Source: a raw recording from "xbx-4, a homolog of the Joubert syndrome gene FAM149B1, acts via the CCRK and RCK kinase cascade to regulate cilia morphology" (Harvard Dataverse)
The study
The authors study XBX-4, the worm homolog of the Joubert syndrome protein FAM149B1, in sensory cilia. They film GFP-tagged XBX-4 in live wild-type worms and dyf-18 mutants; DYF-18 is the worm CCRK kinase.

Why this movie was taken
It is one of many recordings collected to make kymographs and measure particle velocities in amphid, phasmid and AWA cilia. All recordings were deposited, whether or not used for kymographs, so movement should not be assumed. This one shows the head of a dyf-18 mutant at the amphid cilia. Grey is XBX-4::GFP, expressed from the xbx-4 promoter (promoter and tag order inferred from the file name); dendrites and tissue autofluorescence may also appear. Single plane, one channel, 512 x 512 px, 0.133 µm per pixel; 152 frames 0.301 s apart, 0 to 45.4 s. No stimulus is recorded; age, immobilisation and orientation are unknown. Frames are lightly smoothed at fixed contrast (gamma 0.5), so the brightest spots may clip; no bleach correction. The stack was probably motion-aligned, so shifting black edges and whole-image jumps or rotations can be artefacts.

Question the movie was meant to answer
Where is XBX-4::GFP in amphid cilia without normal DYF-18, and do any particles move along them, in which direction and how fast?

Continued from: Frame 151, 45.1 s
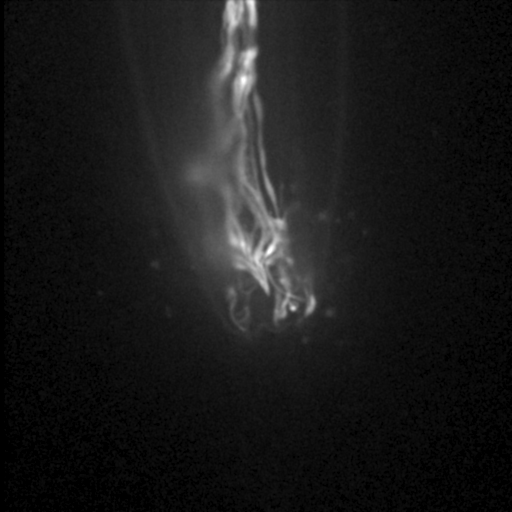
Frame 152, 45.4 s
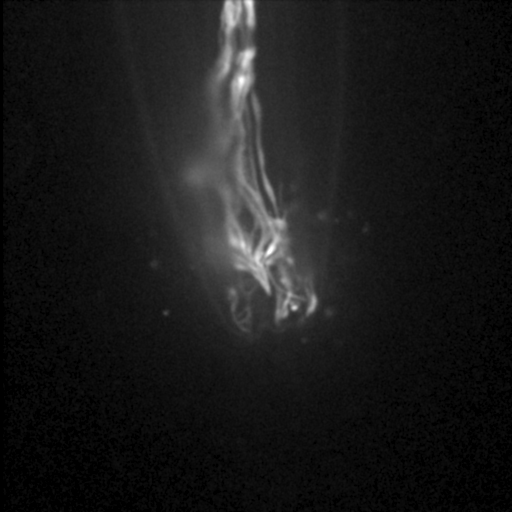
The worm is finishing its swing back toward the hook side, probably as the last bend relaxes. Measured against the mount puncta, the hook's bright spot and the bundle's tip move about 0.3 µm that way, the XBX-4::GFP pools perhaps half as much, and the dendrites' bright stretch slightly the opposite way. This is a tilt of about 1°, barely above frame-to-frame jitter. The opposite loop's fine strands look slightly rearranged, most likely through tilt or focus. A spot sharpening beside the nose lies away from the endings and is probably a drifting particle.

XBX-4 keeps its distribution, and 0.3 s is too short to test transport. Over the whole recording, XBX-4 stays in dendrites, pools at the presumed ciliary bases and slender endings, while muscle-driven tissue motion accounts for the shared shifts. No particle could be followed, so direction and speed remain unmeasured. Hidden trains remain possible, and any effect of losing DYF-18 needs matched wild-type recordings.

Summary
Amphid neurons send dendrites to the nose, where their cilia sample chemicals. In normal channel cilia, kinesins and dynein carry IFT trains; CCRK-family kinases such as DYF-18 limit cilium length and tune transport (PMC9391949). In this dyf-18 mutant, XBX-4::GFP occupies dendrites, bright pools at the presumed ciliary bases, a tapering bundle that is probably channel cilia, and slender endings near the nose. This layout persists from 0 to 45.4 s with only gradual dimming, as expected for a retained or balanced, exchanging population.

The changes come mainly from head movement, probably muscle-driven. The head shortens at about 8.4 s and re-extends by 12.9 s. The nose bends away from the hook side from 15.9 s, eases at 18.6 s and is most bent from 19.2 to 20.7 s. The head then retracts and bends toward the hook by 22.6 s, recovering by 27.7 s. It rests near its starting posture until about 36.4 s, then bends strongly away from the hook from 41.2 s and swings back by 45.4 s. Endings fade and return during these movements, so tilt, blur or focus explains that better than cargo loss.

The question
The movie answers the question partly. XBX-4::GFP is in dendrites, pools at the presumed ciliary bases and the presumed channel cilia, as 0.0, 15.6, 27.7 and 45.4 s all show; without a base or cilium marker, those boundaries are inferred.

No particle could be followed along a cilium, so direction and speed are unmeasured. The strongest test is the quiet period from 27.7 to about 36.1 s, when a normal IFT train would cover about 4 to 10 µm; from about 30 s on, a single compact train brighter than roughly 6% of the bundle's signal should have been visible. Weaker or overlapping trains could still be hidden. The shifts at 21.9 and 25.3 s are shared tissue motion. Quiet stretches of two wild-type recordings from the same set gave no clear trains in the bundle either, and XBX-4 there also fills dendrites and cilia, so nothing here can be attributed to losing DYF-18.

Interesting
First, the bundle's XBX-4 signal ends about 6 µm beyond the pools, several micrometres short of the outermost endings. Cilia may leave focus or lack XBX-4 distally; short cilia would be unexpected, since loss of dyf-18 lengthens cilia in other work (PMC9391949). The endpoint recurs clearly, but its meaning is uncertain; z-stacks with membrane and transition-zone markers, in wild type and mutant, would separate these options.

Second, a looped, branched process and a hook beside a compact bright spot lie near the nose (27.7, 45.4 s). Curved or branched endings near the nose also appear in the wild-type recordings, which weakens the idea that the mutation misshapes them. The spot could be a local accumulation or an overlap; it fades while a neighbouring spot brightens as the nose tilts (43.6 s). Confidence in their identity is low; cell-specific markers and dyf-18 rescue would test it.

Third, the nearly 23 µm between the dendrites' bright stretch and the pools shortens by about 1 µm during retraction (15.6 versus 21.9 s). The outermost dendrite stays straight; an inner one looks slightly wavier only at the peak near 22.6 s, when it also loses focus, and not in the similar shortening at 8.7 s. The dendrites may be elastic or under tension, though tilt could contribute. Confidence is moderate; volumetric imaging with paralysis or laser cutting of dendrites would test this.

